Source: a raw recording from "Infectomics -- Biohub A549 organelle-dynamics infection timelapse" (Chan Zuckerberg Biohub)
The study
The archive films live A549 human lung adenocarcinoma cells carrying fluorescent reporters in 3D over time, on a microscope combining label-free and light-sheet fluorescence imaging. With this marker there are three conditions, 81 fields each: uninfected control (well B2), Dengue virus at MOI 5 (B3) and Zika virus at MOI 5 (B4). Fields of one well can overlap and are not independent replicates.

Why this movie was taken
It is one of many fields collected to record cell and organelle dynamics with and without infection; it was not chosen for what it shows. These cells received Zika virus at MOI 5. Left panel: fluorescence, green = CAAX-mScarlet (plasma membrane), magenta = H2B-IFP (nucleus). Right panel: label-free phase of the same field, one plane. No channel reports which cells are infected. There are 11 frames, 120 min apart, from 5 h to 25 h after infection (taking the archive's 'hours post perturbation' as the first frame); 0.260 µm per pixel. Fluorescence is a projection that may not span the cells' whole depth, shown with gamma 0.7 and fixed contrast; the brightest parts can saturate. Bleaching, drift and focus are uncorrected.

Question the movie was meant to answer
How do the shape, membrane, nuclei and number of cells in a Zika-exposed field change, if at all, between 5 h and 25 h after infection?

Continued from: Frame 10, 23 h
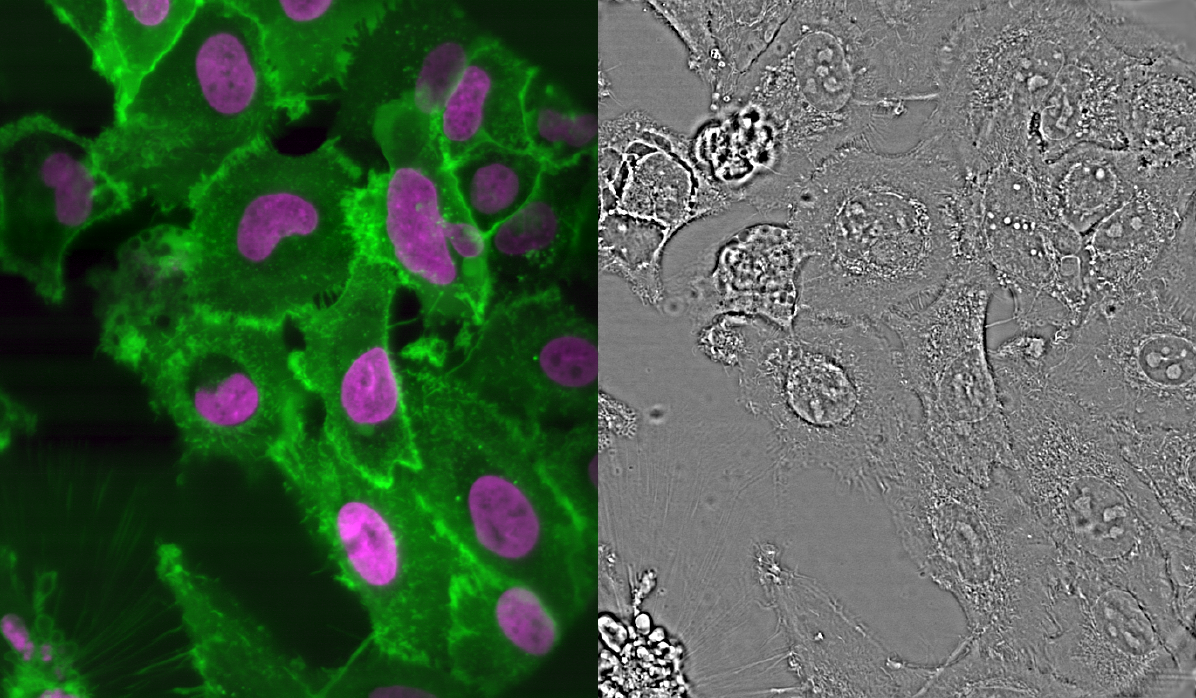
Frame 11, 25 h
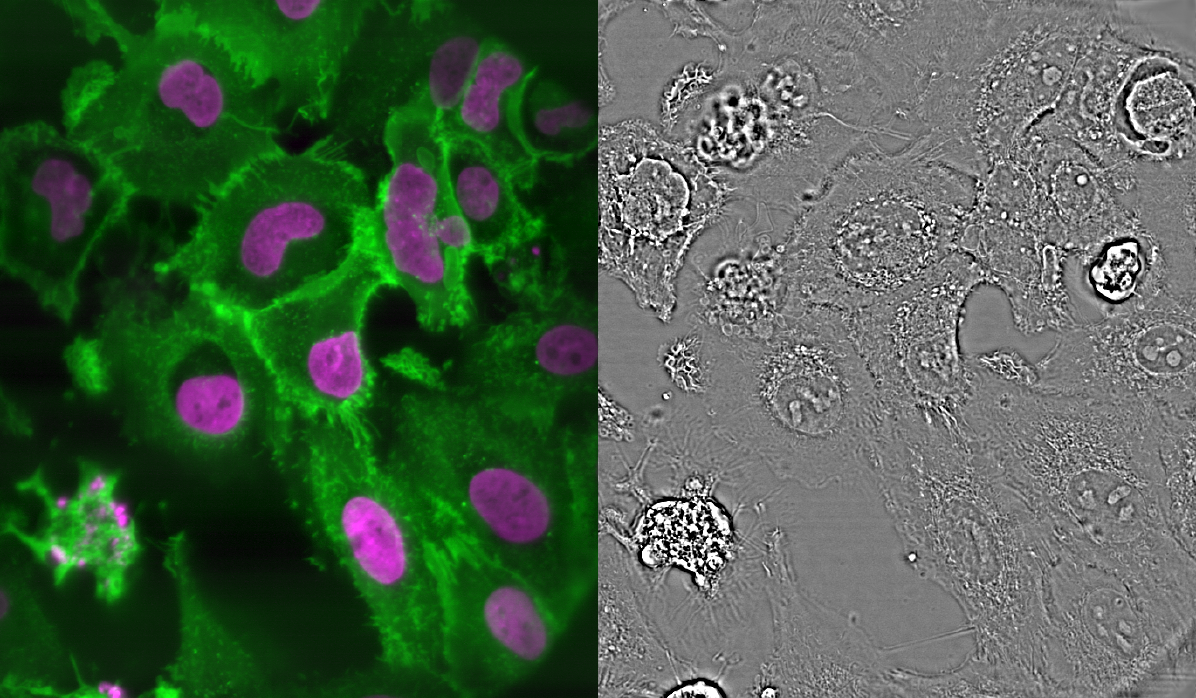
Death is still spreading while many neighbours stay attached. At right, the dim-nucleus cell that slid past the crawling cell at 15 h has shrunk to a refractile ball with a few H2B specks, probably another apoptosis. The lower-left corpse, or a second daughter's, now lies over the retraction fibres with chromatin beads scattered through its blebbed membrane, and a second refractile body with a bright chromatin piece sits at the bottom edge. The two earliest corpses have almost lost CAAX signal. At upper right, one cell has rounded up around an indented nucleus; its fate is unknown.

In the crescent cell the marker-free zone is about twice its 19 h area and flattens the nucleus. It looks granular in phase, so an organelle-rich mass fits better than a fluid vacuole. The large cell's nucleus curves around a similar zone, and the upper nucleus has become indented. Zika replication vesicles cluster on one side of the nucleus in infected A549 cells (PMC13288479), but cells here had such zones at 5 h, so they do not mark infection. The crawling cell has withdrawn its lower edge, yet keeps firm contacts. Over 20 h, early division and spreading raised the count to about 22 nuclei at 19 h, and the later deaths brought intact nuclei back to about 16.

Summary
These A549 cells stay attached by balancing actin-driven protrusion, adhesion and cortical contraction, while the nucleus yields to whatever presses on it. At 5–7 h a mitotic cell divided and its daughters respread. From 7 to 15 h blebbed, compact cells flattened, and a crawling cell released its tail, leaving CAAX-marked retraction fibres. By 17–19 h neighbours had closed a gap and built continuous borders. One cell's nucleus was distorted at 9 h, recovered by 13 h, and creased at 19 h.

Death first became clear at 21 h, when two neighbours collapsed into blebs with condensed H2B-marked chromatin. Lower-left cells followed at 23 h and probably the dim-nucleus cell at right by 25 h. Some nuclei curved around perinuclear zones lacking CAAX and H2B, but such zones were present at 5 h and also occur in an uninfected control field. In other work, the impedance of A549 layers given Zika starts to fall at about 24 h (PMC9431523), so the timing of death is compatible with infection, but no channel shows it. Many cells remained spread and in contact.

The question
The movie answers partly: it describes change but not its cause. Shape moved from compact or loosely joined (5 h) to spread and packed (15–19 h), then some cells collapsed (21–25 h). Membrane became less ruffled or blebbed in the recovering cells, and gained continuous borders before deaths left blebs and fibres. Nuclei bent, budded or bordered by marker-free zones were present from 5 h; what was new late was fragmented chromatin in dying cells. About 15 nuclei were visible at 5 h, about 22 at 19 h and about 16 intact ones at 25 h, with entry and exit mixed into birth and death. In three uninfected fields counts rose throughout (about 18 to 35, 15 to 26 and 24 to 36), and I saw debris but no comparable collapse into blebs with condensed chromatin. Two other Zika fields had blebbed corpses late. Late death therefore goes with the Zika well, but this is one well per condition, and infection of any dying cell is unproven.

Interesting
1. Nuclei bend around rounded, granular zones that exclude both markers. One zone doubled from about 53 to 110 µm² between 19 and 25 h, yet zones of similar size appear at 5 h and at 17 h in an uninfected field. They are probably ordinary organelle masses, although Zika replication vesicles also cluster on one side of the nucleus in A549 cells (PMC13288479). I am confident of the deformation, and that it cannot by itself mark infection. Staining for dsRNA, Zika NS proteins, ER and lysosomes in matched wells would separate these.

2. The right-hand cell apparently kept a chromatin bud for 20 h, with a neck visible at 21 h, and stayed spread. The bud may be a stable nuclear bleb with weak lamina; in HT1080 cells blebs last about 13 h on average (PMC13761373). I am moderately sure it is one structure, given two-hour gaps. Lamin staining, a nuclear-import reporter and faster 3D imaging would test envelope continuity and rupture.

3. Two neighbours died within the same two-hour interval. They may share infection timing or death signals, or it may be chance; my confidence in a link is low. A caspase reporter with a live infection reporter, and spatial statistics across independent infected and control wells, would test it.

